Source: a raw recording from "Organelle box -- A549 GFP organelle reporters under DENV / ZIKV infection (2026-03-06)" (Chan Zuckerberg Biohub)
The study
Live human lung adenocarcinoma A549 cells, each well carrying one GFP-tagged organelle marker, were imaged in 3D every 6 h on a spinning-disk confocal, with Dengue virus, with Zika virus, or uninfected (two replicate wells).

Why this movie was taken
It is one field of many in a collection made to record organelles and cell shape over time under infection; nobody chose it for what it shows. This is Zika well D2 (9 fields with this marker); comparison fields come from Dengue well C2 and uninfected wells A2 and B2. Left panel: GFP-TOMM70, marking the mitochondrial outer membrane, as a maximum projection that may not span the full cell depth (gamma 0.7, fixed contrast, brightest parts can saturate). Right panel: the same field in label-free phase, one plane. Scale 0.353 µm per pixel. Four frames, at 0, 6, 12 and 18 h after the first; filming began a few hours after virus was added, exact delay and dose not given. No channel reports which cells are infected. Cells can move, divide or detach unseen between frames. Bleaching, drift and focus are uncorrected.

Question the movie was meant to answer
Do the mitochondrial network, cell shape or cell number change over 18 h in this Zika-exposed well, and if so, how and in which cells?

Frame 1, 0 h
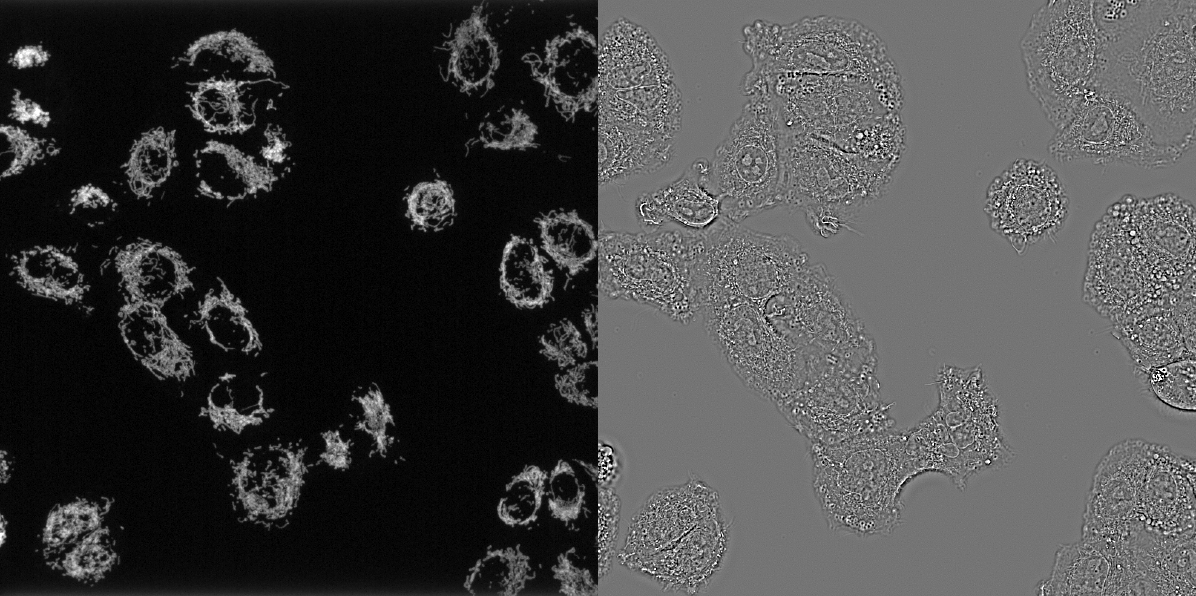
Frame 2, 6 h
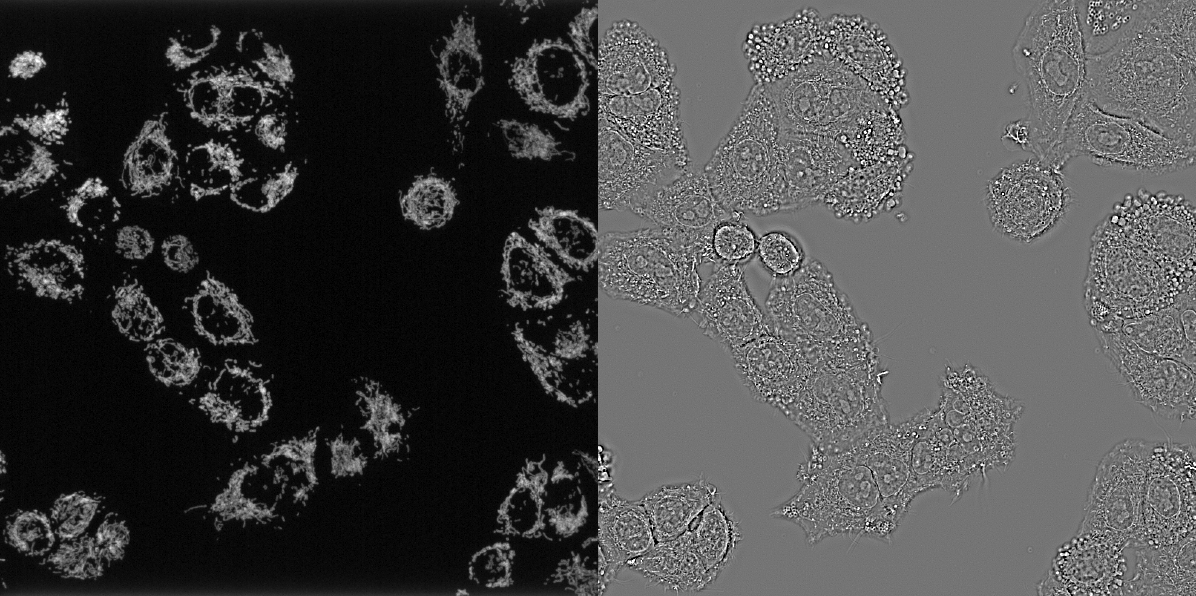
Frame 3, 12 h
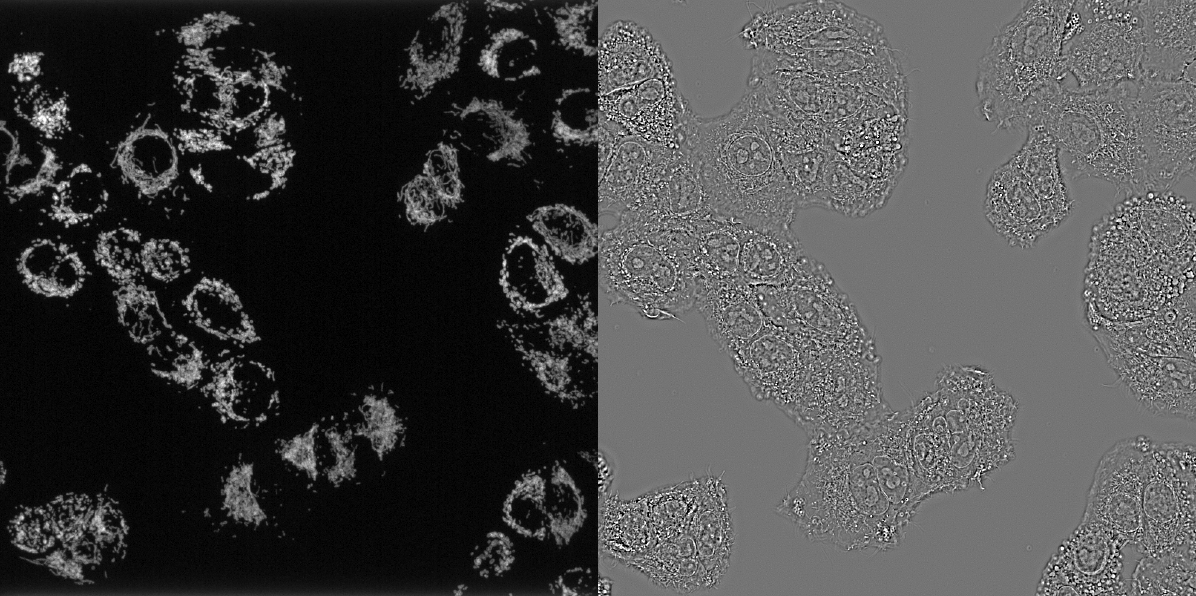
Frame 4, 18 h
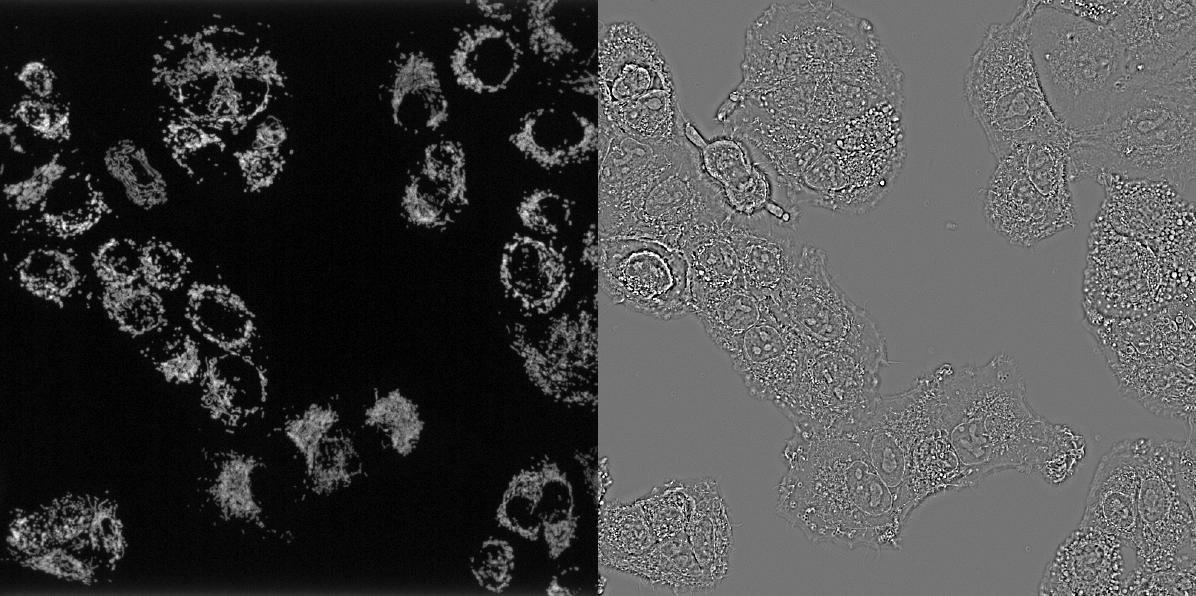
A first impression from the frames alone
Mitochondrial beading appears cell by cell in neighbours and may follow a spatial order. At 0 h most central-island cells have threads. At 6 h the clearest shortening is in the cell left of the rounded pair. By 12 h that cell, its upper-left neighbour, the former rounded pair and the spindle-shaped cell are mostly beads, while one daughter of the second pair still has long threads. By 18 h that daughter is beaded too, and the lower central cells still hold dense, fine networks. This is more specific than patchiness: the state seems to reach touching cells in sequence. Local viral spread or a paracrine signal such as interferon or ROS could do this, but so could shared ancestry or a shared microenvironment. Four frames and one island cannot separate order from chance, and several bright cells farther up-left already held short pieces at 0 h.

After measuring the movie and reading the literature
Mitochondria bead cell by cell, without contact order
In one Zika-exposed field, 17 of 25 followed cells with thread-like mitochondria at the start had beaded ones 18 hours later, in separate islands as well as the central one, and we found no sign that the change passed from one touching cell to the next.

What fails first: the spatial order was not found, and its decisive test, viral antigen in the same cells with imaging every 15-30 min, cannot be run here. The change itself is real. Of 25 traceable cells or daughters with threaded mitochondria at 0 h, 17 scored as beaded at 18 h, and beads and rings are plain by eye. Brightness and sharpness are stable.

The rise appears in all three Zika fields opened, two of them non-overlapping, with little change in two uninfected fields and one Dengue field. All Zika fields come from one well with no infection marker, so virus as cause is untested here. Published work links fragmentation to Zika protein level per cell (PMC7785723).

The proposed path through the central island omits the lower end cell, which is beaded at 12 h while a daughter nearer the top is still threaded. A cell near the upper-left beaded cells stays threaded in all four frames. In separate right-hand islands 6 of 10 threaded cells bead in the same period. Neighbours are no more alike than chance at 12 or 18 h, and the most beaded neighbour does not predict later beading (r=.04, p=.39, 55 transitions). That test would catch r=.4 in 93% of trials but r=.2 in only 43%.

Evidence against this reading must be weighed. ZIKV_8 clusters at 12 h (p=.003) and 18 h (p=.010), and still does after allowing for brightness; ZIKV_5 does so only weakly at the widest radius. The main field shows some clustering at 0 h, and an uninfected field does at the widest radius. In ZIKV_8, 17 transitions gave no neighbour effect, too few to exclude one. Conversion is not cleanly one-way: 6 of 22 cells beaded at 12 h fell back at 18 h. The cut-off also labels 40-42% of uninfected cells as beaded, and the lower group is not clearly spared by score.

Projection matters. A maximum projection can make crossing or end-on threads look like beads, merge dense beads into networks, and miss part of a cell; this may explain some fallbacks and the lower group. It does not readily explain the rise in Zika fields under the same projection as the flat uninfected fields, or isolated beads and rings in flat cells. Six-hour sampling of four frames can also make independent conversions look like a sequence.

Cells most plausibly fragment asynchronously, and the path was picked by eye from many converting cells. Mitosis is not the general cause: 8 of 12 undivided threaded cells beaded. What remains is a live A549 example of a known effect, plus one clustered field worth staining.

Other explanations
1) Local spread by contact, virus or paracrine signal (about 12%). For: ZIKV_8 clusters at 12 and 18 h, also after regressing out brightness (p=.012 at each time); S is beaded at 12 h and touching T by 18 h (.039 to .140). Against: neighbour state does not predict later beading in the main field (55 transitions) or ZIKV_8 (17); J never converts; islands apart convert together. Weak effects (r about .2) would be missed more often than not.
2) Shared ancestry, similar exposure or microenvironment (about 10%). For: daughters of B, and of R at 12 h, look alike; GFP brightness clusters. Against: daughters of C differ at 12 h (.038, .102). This would explain ZIKV_8 clustering without any spread.
3) Mitosis (under 5% as general cause). Against: 8 of 12 cells followed undivided and threaded at 0 h were beaded at 18 h (D, E, O, Q, S, T, X, ac); dividing J and new R daughters are threaded.
4) Imaging or well-specific stress (about 8%). Light damage alone is argued against by little change in uninfected wells; a stress peculiar to the single Zika well is not excluded.

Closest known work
Nearest: PMC7785723 (passages opened). Zika fragments mitochondria into short rods and swollen puncta at 24 h in neural stem cells and SNB-19, increasing with NS1 per cell. Same: fragmentation and dependence on the individual cell. Differs: fixed end point, other cell types, infection identified by staining. Left as new: only live tracking in A549 of asynchronous conversion, without infection identity; no new mechanism.
PMC7381349 (passages opened): increased fragmentation in Zika-infected RPE cells fixed at 48 h; no time course or neighbour analysis in the passages read.
PMC10723532 (passages opened): Zika NS1 nanotubes carry viral material to neighbours, including in A549; a route for spread, but no beading wave in the passages read.
PMC3542011 (abstract only): fragmentation in G2/M.
PMC10790754 (abstract only): rotavirus calcium waves prime uninfected neighbours.

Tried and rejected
Fragment length by connected components: dense beads merge as threads do. Structure-tensor coherence AUC .81 and sharpness AUC .73, against 1.00 for the Hessian ratio; the 13 beaded and 14 threaded cells were picked by eye without blinding and the best metric was chosen on them, so AUC is optimistic. Cell centres were placed by hand with nearest-centre assignment, which mixes touching cells and would tend to create clustering. Many radii and frames were tested without correction. Results favouring clustering: main field at 0 h p=.019 (60 px) and .037 (110 px), p=.072 at 75 px; the combined score at 6 h, 110 px, p=.026; ZIKV_8 as above; ZIKV_5 at 110 px p=.042. Uninfected B2 at 110 px p=.024 as well. The 0 h clustering was not followed by neighbour-dependent conversion.

